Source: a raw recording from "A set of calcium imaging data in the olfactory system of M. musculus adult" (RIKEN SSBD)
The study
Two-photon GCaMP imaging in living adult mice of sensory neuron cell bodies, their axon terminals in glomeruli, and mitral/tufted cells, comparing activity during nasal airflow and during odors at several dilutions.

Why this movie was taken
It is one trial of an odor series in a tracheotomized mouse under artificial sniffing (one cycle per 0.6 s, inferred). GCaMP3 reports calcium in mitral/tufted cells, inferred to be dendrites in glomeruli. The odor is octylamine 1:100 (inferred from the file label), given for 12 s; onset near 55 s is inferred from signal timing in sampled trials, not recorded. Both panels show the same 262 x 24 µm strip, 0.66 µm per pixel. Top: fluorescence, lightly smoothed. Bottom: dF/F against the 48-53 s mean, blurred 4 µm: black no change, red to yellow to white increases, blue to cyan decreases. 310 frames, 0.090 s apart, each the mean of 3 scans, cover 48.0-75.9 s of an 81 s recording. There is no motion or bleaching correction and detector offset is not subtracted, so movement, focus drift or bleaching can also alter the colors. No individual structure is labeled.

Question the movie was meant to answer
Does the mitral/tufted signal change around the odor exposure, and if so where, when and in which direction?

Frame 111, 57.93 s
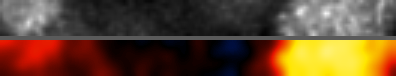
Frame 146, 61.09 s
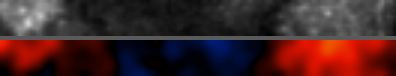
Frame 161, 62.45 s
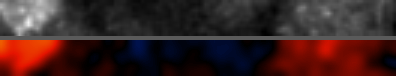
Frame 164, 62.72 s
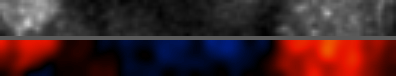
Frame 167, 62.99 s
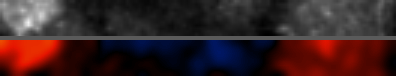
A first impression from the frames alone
Far-end sniff phase keeps moving later during odor and is different again in the late response. Using the crest times in the notes, the patch keeps a period of about 0.60 s from 48.7 to 64.25 s. On that clock the far end crests about a quarter cycle late at 56-58 s, about half a cycle late by 62-64 s, and roughly 0.7 cycle late (or 0.3 cycle early) at 71-75 s. The one clear late patch upswing, at 74.46 s, still fits the old clock, so clock drift alone is unlikely. The late response is therefore not a simple return of the onset response. Established: mitral/tufted firing phase depends on input strength and inhibition. Inference: progressive adaptation may delay recruitment, and the late response may be driven in another part of the sniff, perhaps by rebound after inhibition or by outgoing air. Sampling limits each crest to about 0.15 cycle.

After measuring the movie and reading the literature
One glomerulus-like patch slips later within each sniff
In four of four recordings from one field of one mouse, one patch of olfactory-bulb dendrites peaked steadily later in each artificial sniff during a 12-second odor, by about a quarter of a cycle, while a second strongly responding patch kept its timing.

What cannot be tested comes first: there is no pump trace, odor trace, sensory-terminal recording or second odor, and the four movies are repeats from one field in one animal. The cause is therefore open. The timing itself is clear.

Air is drawn through this mouse's nose at what behaves as a fixed 0.6 s rhythm. The middle of the strip supplies a clock, with a period of 0.600 s in 4 of 4 trials. Against it the far end moves from 0.24 cycle at 56-58 s to 0.45 at 62-64 s and 0.48 just before odor end, with between-trial scatter of 0.01-0.02. The slope is 0.26-0.30 cycle per 10 s in 4 of 4 trials; in the bright patch, it is 0.00-0.04. In 22-pixel bands, 20 of 20 far-patch measurements shift by +0.18 to +0.26 and 12 of 12 bright-patch measurements by no more than 0.03. Middle bands are mostly too weak to judge, so the firm control is one territory.

Averaging three scans, selecting this excerpt and the uneven trend do not create the effect: 200 synthetic runs with fixed phase and these features return fixed phase. Indicator level does not either, as phase differs by 0.16-0.30 at equal brightness.

The first reader's late-response claim needs narrowing. By 73-75.5 s the phase is 0.11-0.19 later than at odor end in 4 of 4 trials on the extrapolated clock, and 0.04-0.16 later with the clock measured in the same window. No distinct jump at odor end is shown, and a clear further climb within the late response appears in only 2 of 4 trials. It does not return to the onset phase, but it resembles the end-of-odor phase more than a switch to another part of the sniff.

Adaptation may contribute: the nearest paper I opened reports delays of 4-24 ms by the seventh sniff (PMC4672005), against about 150 ms here. Adaptation alone is a poor fit, because the bright patch adapts without drifting. I favor, as inference, falling drive with persisting early-sniff inhibition. Two inputs of fixed phase whose balance changes can also fit the data, and retained odor on outgoing air is possible. What remains as new is the size, the steady course and the restriction to one of two strongly responding patches. I found no such report, but could not read the likely source paper, so its absence there is not established.

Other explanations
1. Two fixed-phase inputs with changing balance: not excluded, about 0.25. Solving for inputs at 0.22 and 0.64 gives positive amplitudes in nearly all windows; the early one must rise from about 0.18-0.26 to 0.37-0.44 and then fall, the late one rise from 0.01-0.06 to 0.32-0.42 and fall. A constant-total cross-fade is disfavored, since amplitude does not dip midway and the waveform stays single-peaked, but this is not a proof. Recruitment of different mitral and tufted dendrites is a form of this rival.
2. Odor retention or release on outgoing air: about 0.2. Should also shift the bright patch unless receptors differ; no odor or pump trace.
3. Indicator kinetics or saturation: under 0.05. A first-order sensor lags at most 0.25 cycle, the total seen is about 0.40; phase differs at equal brightness; bright patch flat.
4. Clock drift, motion, focus, bleaching, averaging or trend bias: under 0.03. Same frames give flat bright-patch phase; synthetic control negative.

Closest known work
Nearest, PMC4672005 (opened, passages): awake mouse mitral/tufted spikes; by the seventh sniff excitatory responses are delayed by median 4 ms, sharp ones by 15-24 ms, resembling dilution. Same: later firing with adaptation. Left as new: size (about 150 ms within odor), steady course over about 18 sniffs, and one territory drifting while another does not.
PMC8059884 (opened, passages): glutamate onto mitral/tufted dendrites adapts, facilitates or is suppressed over repeated inhalations; latency differences called consistent across inhalations. No steady phase drift in passages read.
PMC13066794 (opened, passages): mouse glomerular OFF responses, so the late rebound itself is known; no sniff phase in passages read.
PMC7378796 (opened, passages): sniff-locked phases and odor-evoked phase advance in mitral cells; differs, state and odor rather than time in exposure.
PMC6597857 (opened, one passage): late mitral/tufted responses possibly through periglomerular inhibition; single inhalation.
PMC3610170 (opened, few relevant passages): sniff timing predicts population dynamics.
PMC6397952 (abstract only): concentration-change responses.

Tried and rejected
Bright patch as the only clock: rejected after 67 s, replaced by the middle. Far-end pre-odor phase: unusable, so drift toward its airflow phase is untestable. Middle bands as individual controls: mostly too weak. Indicator level, spatial mixing by column and trend bias: tested, none explains the drift. Two fixed inputs: tested and not rejected. Distinct phase jump at odor end and steady drift throughout the late response: not supported in all trials. Ten searches used; source paper and some cited repeated-sampling work not reachable.

